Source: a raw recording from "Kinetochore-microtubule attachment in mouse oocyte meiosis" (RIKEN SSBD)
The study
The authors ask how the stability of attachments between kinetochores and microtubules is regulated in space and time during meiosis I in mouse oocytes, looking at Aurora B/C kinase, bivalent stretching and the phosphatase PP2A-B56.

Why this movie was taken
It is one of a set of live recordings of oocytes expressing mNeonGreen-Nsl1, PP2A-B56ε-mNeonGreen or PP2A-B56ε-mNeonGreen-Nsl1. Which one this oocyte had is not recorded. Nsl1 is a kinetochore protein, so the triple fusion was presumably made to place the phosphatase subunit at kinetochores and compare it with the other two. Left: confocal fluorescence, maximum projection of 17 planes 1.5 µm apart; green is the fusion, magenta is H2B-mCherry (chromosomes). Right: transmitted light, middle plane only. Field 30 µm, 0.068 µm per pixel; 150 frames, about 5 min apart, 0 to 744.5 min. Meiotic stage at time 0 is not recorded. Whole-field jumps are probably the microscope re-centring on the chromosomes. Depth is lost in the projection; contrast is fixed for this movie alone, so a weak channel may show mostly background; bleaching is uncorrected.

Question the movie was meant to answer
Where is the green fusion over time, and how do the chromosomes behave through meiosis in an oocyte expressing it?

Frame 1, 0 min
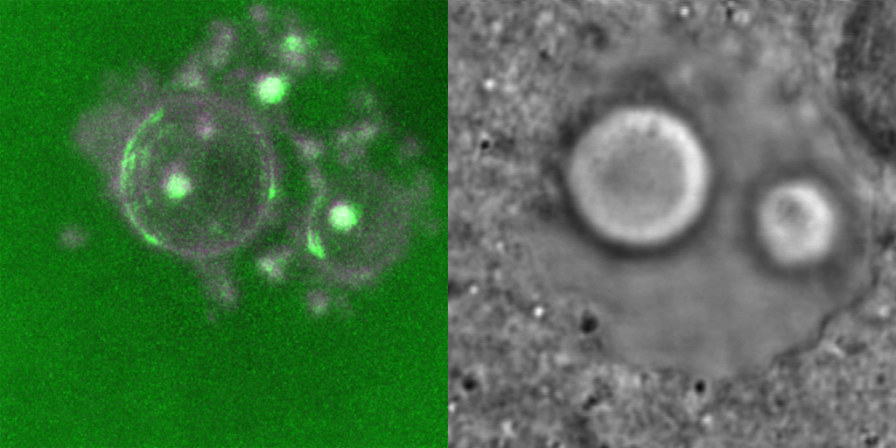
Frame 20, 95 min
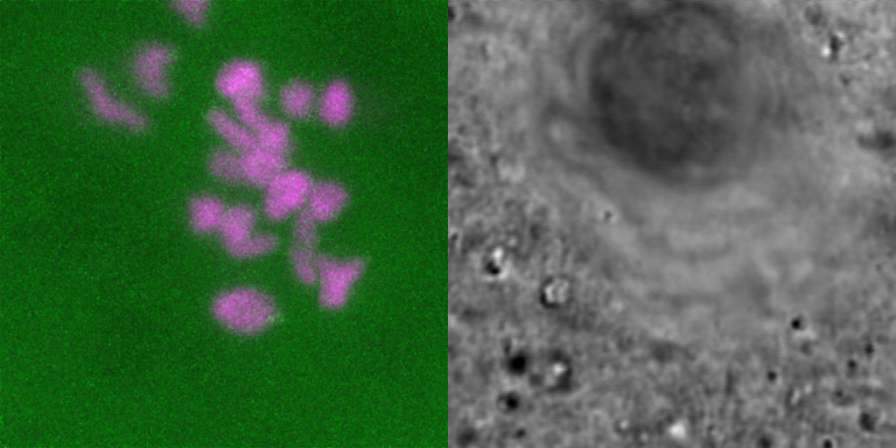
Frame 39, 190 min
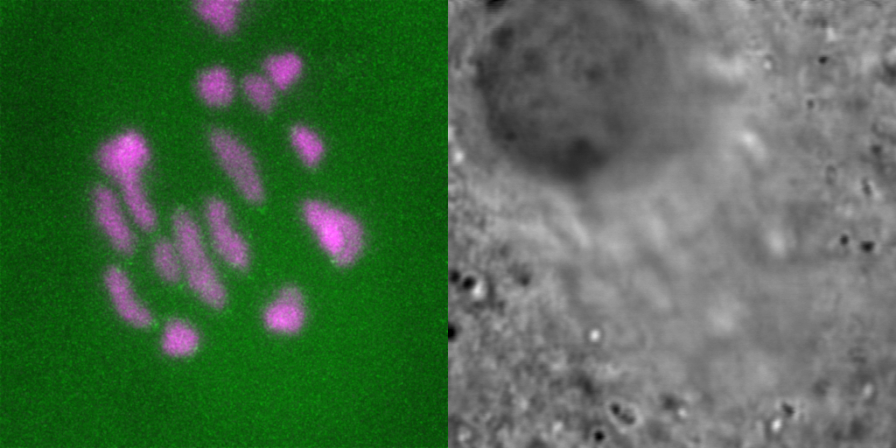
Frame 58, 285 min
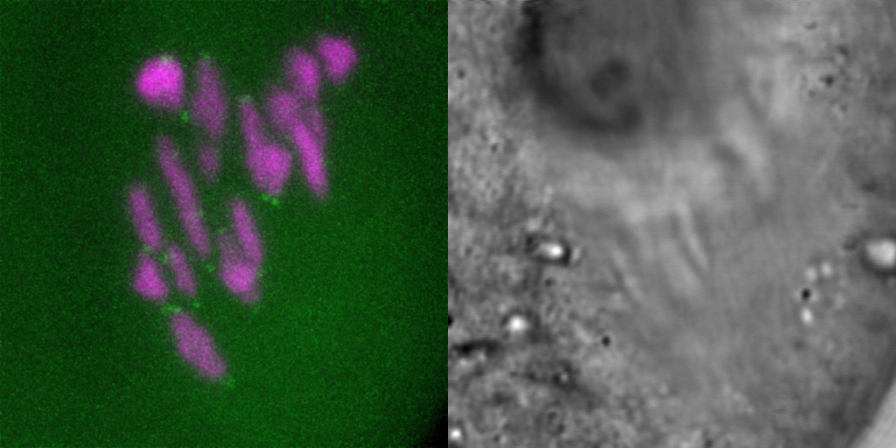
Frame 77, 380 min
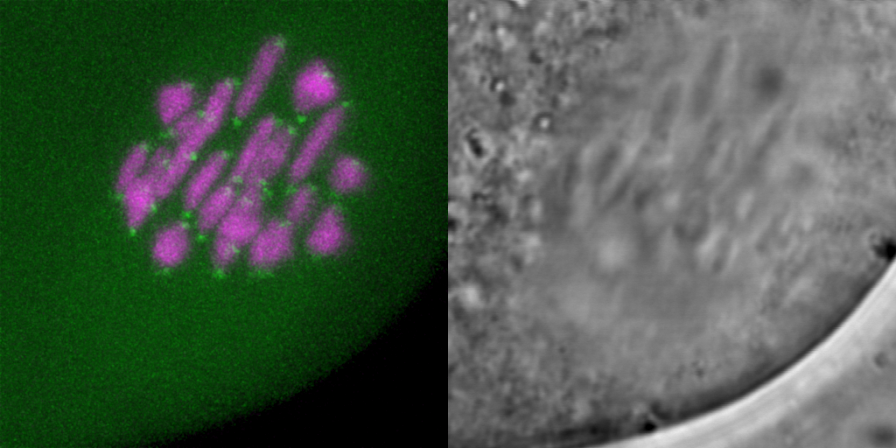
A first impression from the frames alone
A large inclusion may obstruct spindle assembly and delay gathering of bivalents. The dark sphere overlaps or indents the nuclear region at 0-40 min and stays next to the chromosomes after breakdown. At 85-145 min chromosomes lie on more than one side of it or overlap it in projection, including outliers beyond it. The bivalents become a more compact, parallel group only from about 315-400 min, as the sphere leaves their vicinity; the axis also rotates in this window. In other oocyte work, injected RNA is often accompanied by an oil droplet, so the sphere may be one, or a vacuole. A physical obstacle is therefore an alternative to the expressed fusion as a cause of poor congression. It could confound this recording, and could also serve as an accidental test of how an acentrosomal spindle copes with an obstacle. The cause is inferred from timing in one cell.

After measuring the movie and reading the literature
Droplet beside the spindle: obstruction not shown
A 12-14 micrometre droplet-like sphere sits next to the dividing chromosomes of one mouse egg cell, but the chromosomes go on gathering when it comes close again, so this recording does not show that it blocks them, and it cannot rule out a small effect.

First, what could not be tested. Whether a sphere obstructs a spindle needs depth, tubulin and oocytes of the same construct without a sphere. These are projections, the constructs are unrecorded, and none of the four movies is a clear sphere-free control. Cause is therefore untested throughout.

What is seen: in L1 a sphere 12-14 µm across lies beside the nucleus, then overlaps the chromosome group in projection. It is out of focus throughout, and chromosomes up to 5 µm inside its outline must lie above or below it. It may still press on the spindle elsewhere.

The first reader tied gathering of the chromosome pairs to the sphere's departure. That is half right. From frames 28 to 54 the sphere retreats as spread falls (rho -0.85), in the predicted direction, though both drift with time and 15-min differences are not significant (n=8). Then the sphere returns from 11.8 to 8.4 µm by frame 63 and the chromosomes go on gathering. It leaves the field later still. Chromosomes touch the field edge in 25 of 39 frames, so these correlations are fragile either way.

Sister oocytes are also mixed. In favour of a harmless sphere, L7 gathers on a similar curve although its sphere takes another path, crossing the spindle in projection. L5 scatters as widely as L1 early, at 8.3-8.4 µm, while its sphere is about 19 µm away. The wide early stage thus occurs in 1 of 1 oocytes with a distant sphere, and is described as the normal prometaphase belt (PMC12457643). Against, L5 stays wide (6.9-8.2 µm) when its sphere nears the chromosomes; L7 spread rises slightly as its sphere crosses; both have bivalents off the plate. L1's interval from breakdown to anaphase is the longest of the three that divide, about 375 min vs 330 and 305. L10, probably with a sphere, does not divide in the movie.

All three oocytes with a clear sphere reach anaphase I. That matches the nearest opened work, in which injected oil droplets left mouse meiosis I on time (PMC7054987). That this sphere is oil is inferred from appearance.

I conclude that the obstruction reading is not supported by its stated timing, but not refuted; a modest effect remains possible (about 0.15 as stated in the novel case). The useful outcome is a caution for users of this set: large spheres near the spindle occur in three of four movies, probably four, and are uncontrolled. Source text was unavailable. Interest is low.

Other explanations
1. Sphere obstructs gathering (first reader): main cause about 0.12; some contribution about 0.25. For and against as above; untested.
2. Green fusion alters congression or timing: about 0.2 for a contribution. Constructs are unrecorded; L1's kinetochore signal is weaker and its cytoplasm brighter in display (contrast set per movie). Not testable.
3. Spindle migration to the cortex separates the two, so retreat and gathering share a cause in time: about 0.6 for the final departure. The cortex enters the field as the sphere leaves. It also could explain part of rho -0.85, as inference.
4. Vacuole or other body rather than oil: about 0.15-0.2. Composition was not measured; the green inside/outside ratio (median 0.99) is uninformative.
5. Measurement artefact: edge clipping (25 of 39 frames), re-centring and projection could create or hide the distance-spread relation.

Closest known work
Nearest, opened: PMC7054987, Colin et al. 2020. Fluorinert droplets, 5 to almost 30 µm, in mouse oocytes; meiosis I described as unperturbed, with division on time and a polar body; 11 of 12 droplets centred before polar body extrusion while the spindle moves outward. Same: species, stage, size. Left as new: only whether a droplet touching the spindle shifts individual bivalents, which no passage read reports and these movies do not establish.
PMC12457643 (opened): normal prometaphase belt, then spindle elongation and bivalent stretching; no droplet in the passages read.
PMC7253481 (opened): RNA-injected mouse oocytes with H2B-mCherry; metaphase I sampled at 5.5 and 8 h after breakdown; no droplet in the passages read.
PMC3246454 (not opened, abstract): Xenopus-extract spindles around RCC1 beads; chromatin substitutes, not passive obstacles.

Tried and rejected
Whole-course correlation (rho -0.001) included the early expansion and hid the f28-54 anticorrelation; superseded by a check. Rotation test as proof of no avoidance: withdrawn, no working positive control. My first statement that L5's droplet nears to 13-14 µm used rough centres; remeasured as 15.3-15.5 µm at f64-67 (hand-set). Green dimming as a depth cue: 0.99 in L1, 0.68-1.38 in L7, uninformative. Orientation coherence: merged masks, not used. Fits after f69: sphere cut by the field edge, rough. L10 as sphere-free control: a round body enters at its edge.

